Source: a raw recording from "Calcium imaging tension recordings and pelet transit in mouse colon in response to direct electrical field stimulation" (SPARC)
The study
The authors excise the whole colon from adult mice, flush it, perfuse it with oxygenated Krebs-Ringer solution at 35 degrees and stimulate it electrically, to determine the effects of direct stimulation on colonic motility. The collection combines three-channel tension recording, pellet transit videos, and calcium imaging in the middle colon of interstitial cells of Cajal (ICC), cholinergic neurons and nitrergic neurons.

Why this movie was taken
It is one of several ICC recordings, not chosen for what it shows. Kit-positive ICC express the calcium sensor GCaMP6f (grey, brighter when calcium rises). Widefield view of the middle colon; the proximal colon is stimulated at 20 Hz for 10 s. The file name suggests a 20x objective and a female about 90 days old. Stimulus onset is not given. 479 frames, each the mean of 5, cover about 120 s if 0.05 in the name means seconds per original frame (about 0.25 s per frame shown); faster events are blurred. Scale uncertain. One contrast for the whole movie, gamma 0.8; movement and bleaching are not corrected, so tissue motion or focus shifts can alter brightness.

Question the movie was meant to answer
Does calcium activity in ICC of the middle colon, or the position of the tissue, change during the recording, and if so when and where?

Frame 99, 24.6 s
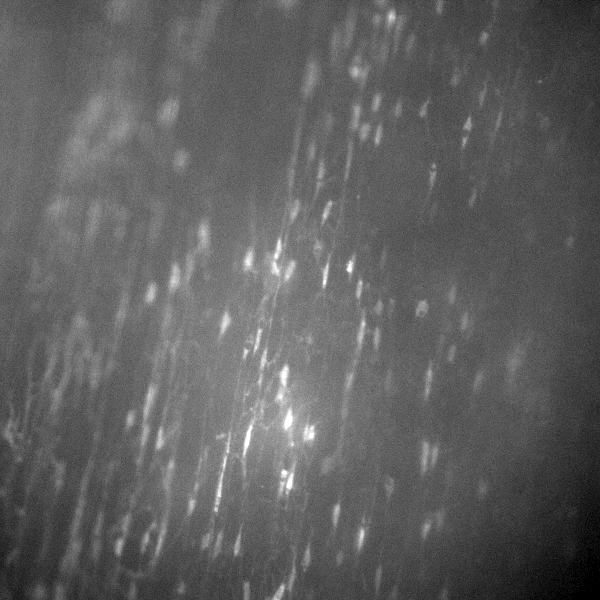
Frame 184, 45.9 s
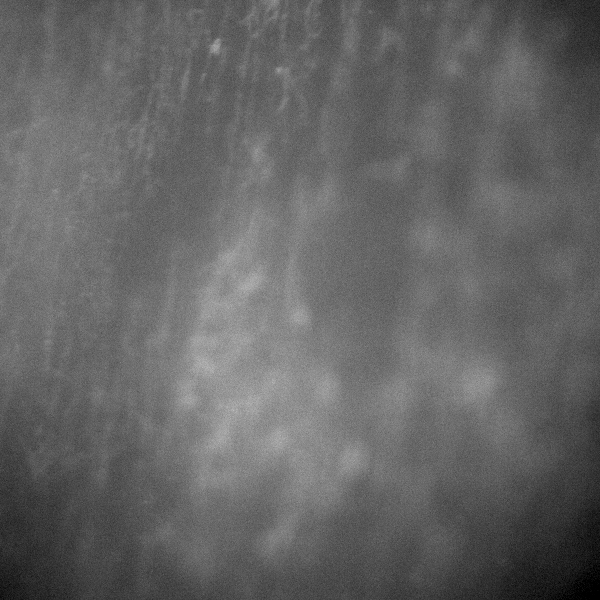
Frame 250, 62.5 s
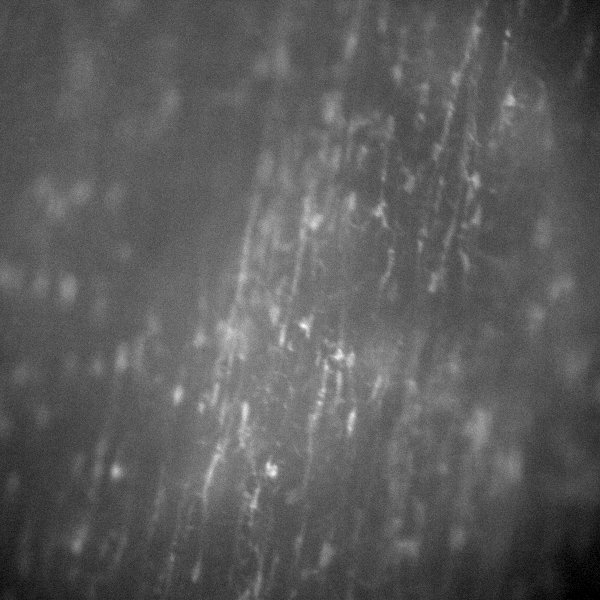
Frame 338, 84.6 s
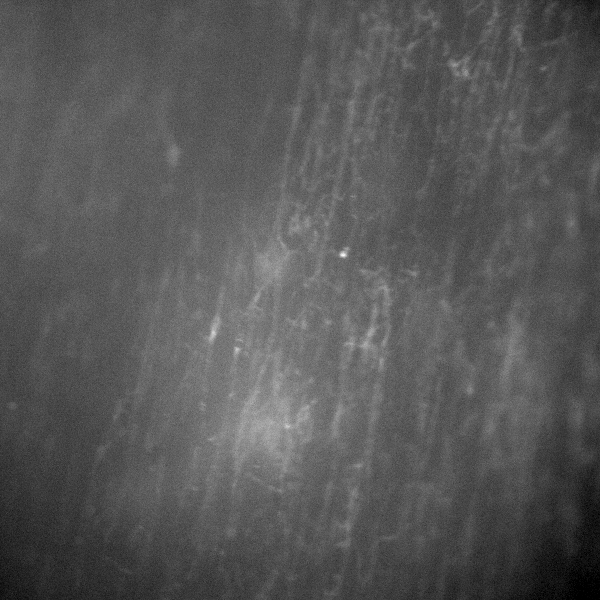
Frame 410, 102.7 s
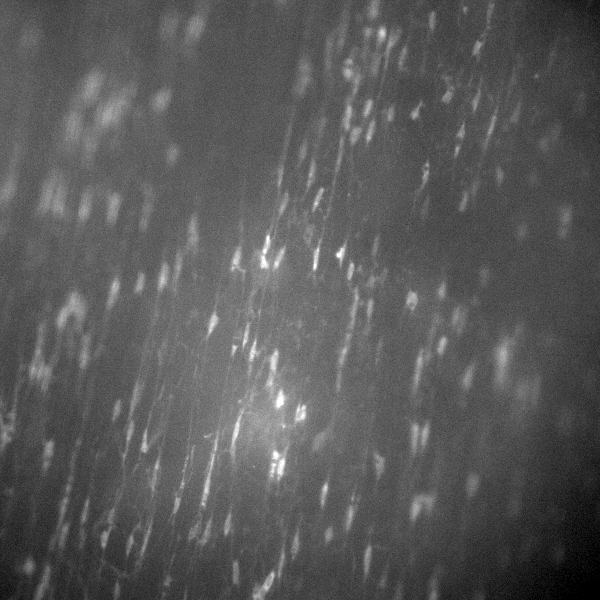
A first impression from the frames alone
Waves start on the far flank, then on both flanks, then almost everywhere at once, before the old entry flank leads again. My notes from the frames: at 64-65.5 s GCaMP6f rises first on the far flank and last in the middle. At 68.3-69 s both flanks light together and the middle follows. By about 73 s activation is nearly simultaneous, and from about 77 s the usual flank leads again. In coupled-oscillator networks the site with the shortest cycle leads. A brief change of leader therefore suggests (inference) that the perturbation raised excitability unequally along the wall, so that a second pacemaker site competed and fronts collided in the field. If the slow direction of travel is the gut axis, this is a transient reversal of propagation direction, which would matter for pellet movement. A front arriving obliquely or through another depth could look similar.

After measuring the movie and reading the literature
Gut pacemaker waves briefly reverse after stimulation
In one recording of a mouse colon that was electrically stimulated, calcium waves in the pacemaker cells, which had always crossed the view from right to left, ran left to right for three waves after the tissue was disturbed, then lit the view almost at once, and slowly drifted back towards the old direction.

Two parts of the reported finding did not hold: a collision of fronts from two flanks, and the idea that the leading flank has the shortest cycle. What remains is a short reversal, firm in 3 of 17 waves after the disturbance in one recording.

Interstitial cells of Cajal pace the small rhythmic contractions of the colon. Here their calcium waves cross the field as fronts parallel to the cell bundles. Before the disturbance the right flank leads in 10 of 10 waves, by about 2-3 s. At about 40 s the tissue is pulled out of place and focus, presumably by the stimulus and the contraction it evokes, and until about frame 220 no wave can be timed. The next two waves, 222 and 235, give conflicting answers in two measures and are not counted. The waves at 248, 262 and 277 run left to right in both measures (for example 262: +1.9 [1.1,2.6] and +3.8 [2.5,4.8] frames). The wave at 292 is flat. From 307 the right leads in 11 of 11, reaching about -7 frames at 454 against -10 to -12 before. Waves before the disturbance and late waves read correctly with the same code, and further averaging does not change the signs. Averaging and mixed depth could, however, have produced the faint two-flank start at 68-69 s, which is one frame or less and appears in one measure only. In the 64-65.5 s wave the right flank, not the middle, is last.

Why it happens is not tested. From wave 262 to 323 the left cycle is about 0.9-1.1 frames longer than the right, so the left lead looks inherited and then lost. That favours a phase offset over a faster second pacemaker. Three results weaken this: in mean brightness the left gains between 222 and 248, the lag stalls from 323 to 355, and the reversed waves all fall while the tissue is still returning, so direct neural drive is possible.

A second ICC movie also loses its gradient, with small reversals in 3 of 17 later waves, unregistered and without a steady return. A third shows no reversal. No unstimulated control exists here.

The likely companion paper reports myogenic movements in both directions but, in the passages read, no ICC wave direction after stimulation. The nearest known result, PMC3618275, has rat colon ripples that often change direction and are excited for 30-60 s after large contractions. What is left as new is watching this in ICC calcium in mouse, wave by wave: a new case of a known behaviour.

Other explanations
(a) Reader's version, a second pacemaker on the far flank with the shortest cycle: about 20%. For: shorter cycles after the disturbance; left gains from 222 to 248 in mean brightness only. Against: from 262 onward the left cycle is the longer; no collision line is established.
(b) Direct neural drive sweeping with the evoked anterograde contraction: about 18%. For: all 3 reversed waves, and the flat one, fall while the tissue is still returning, and the likely companion paper reports anterograde contractions. Against: the gradient stays weak after about frame 323, when the spot is back in place.
(c) Motion, refocus or leftover glow: about 7%. For: the two measures disagree at 222-235, and differ about twofold in size at 248-277. Against: they agree in sign at 248-277; the same code reads waves before and late correctly.
(d) Spontaneous direction change: about 5%. For: rat ripples switch often and the second movie changes sign again late. Against: 10 of 10 uniform waves before.

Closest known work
Nearest, opened (passages): PMC3618275, rat colon. Ripples at the slow-wave frequency of ICC often run retrograde and change direction frequently; long-distance contractions are followed by 30-60 s of high excitation with ripples mostly retrograde, sometimes antegrade. Left as new: the change seen in ICC calcium, in mouse, after stimulation, wave by wave through zero and back.
PMC4740389 (passages): mouse small-intestine ICC modelled as weakly coupled oscillators; a frequency gradient sets the phase lag, and noise with weak coupling switches direction. No post-stimulus return in the passages read.
PMC7806270 (passages): propagating calcium waves in mouse colon submucosal ICC at about 15/min; no reversal in the passages read.
PMC11937701 (passages): see source section.
PMC6416298 (passages): nitrergic suppression of ICC calcium in proximal colon; no wave direction in the passages seen.
Koh et al. 2022 PNAS, post-stimulus responses from ICC: seen only as a citation, not found by search, not tested.

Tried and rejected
First spot tracking started at a wrong position; discarded and redone. Reversal at 222-235: not upheld. Collision of two fronts: only one of two measures. Shortest cycle leads: the left cycle is longer from 262. Exponential recovery: time constant 102 +/- 36 frames, but 193 with the asymptote fixed at -11, and the lag stalls at 323-355, so no time constant is claimed. Waves at 175-220 could not be timed.
Averaging: each frame is the mean of 5, so lags below about 0.25 s are blurred. A further 3-frame running mean left the slopes almost unchanged (wave 262 +1.9/+3.9; 277 +0.7/+1.6; 93 -9.9/-10.1), so averaging does not create the sign change; it does limit the two-flank question. Widefield view mixes depths and remains a caveat while the tissue is displaced.
Not possible here: unstimulated control, stimulus timing, depth-resolved imaging, registration of the second movie.

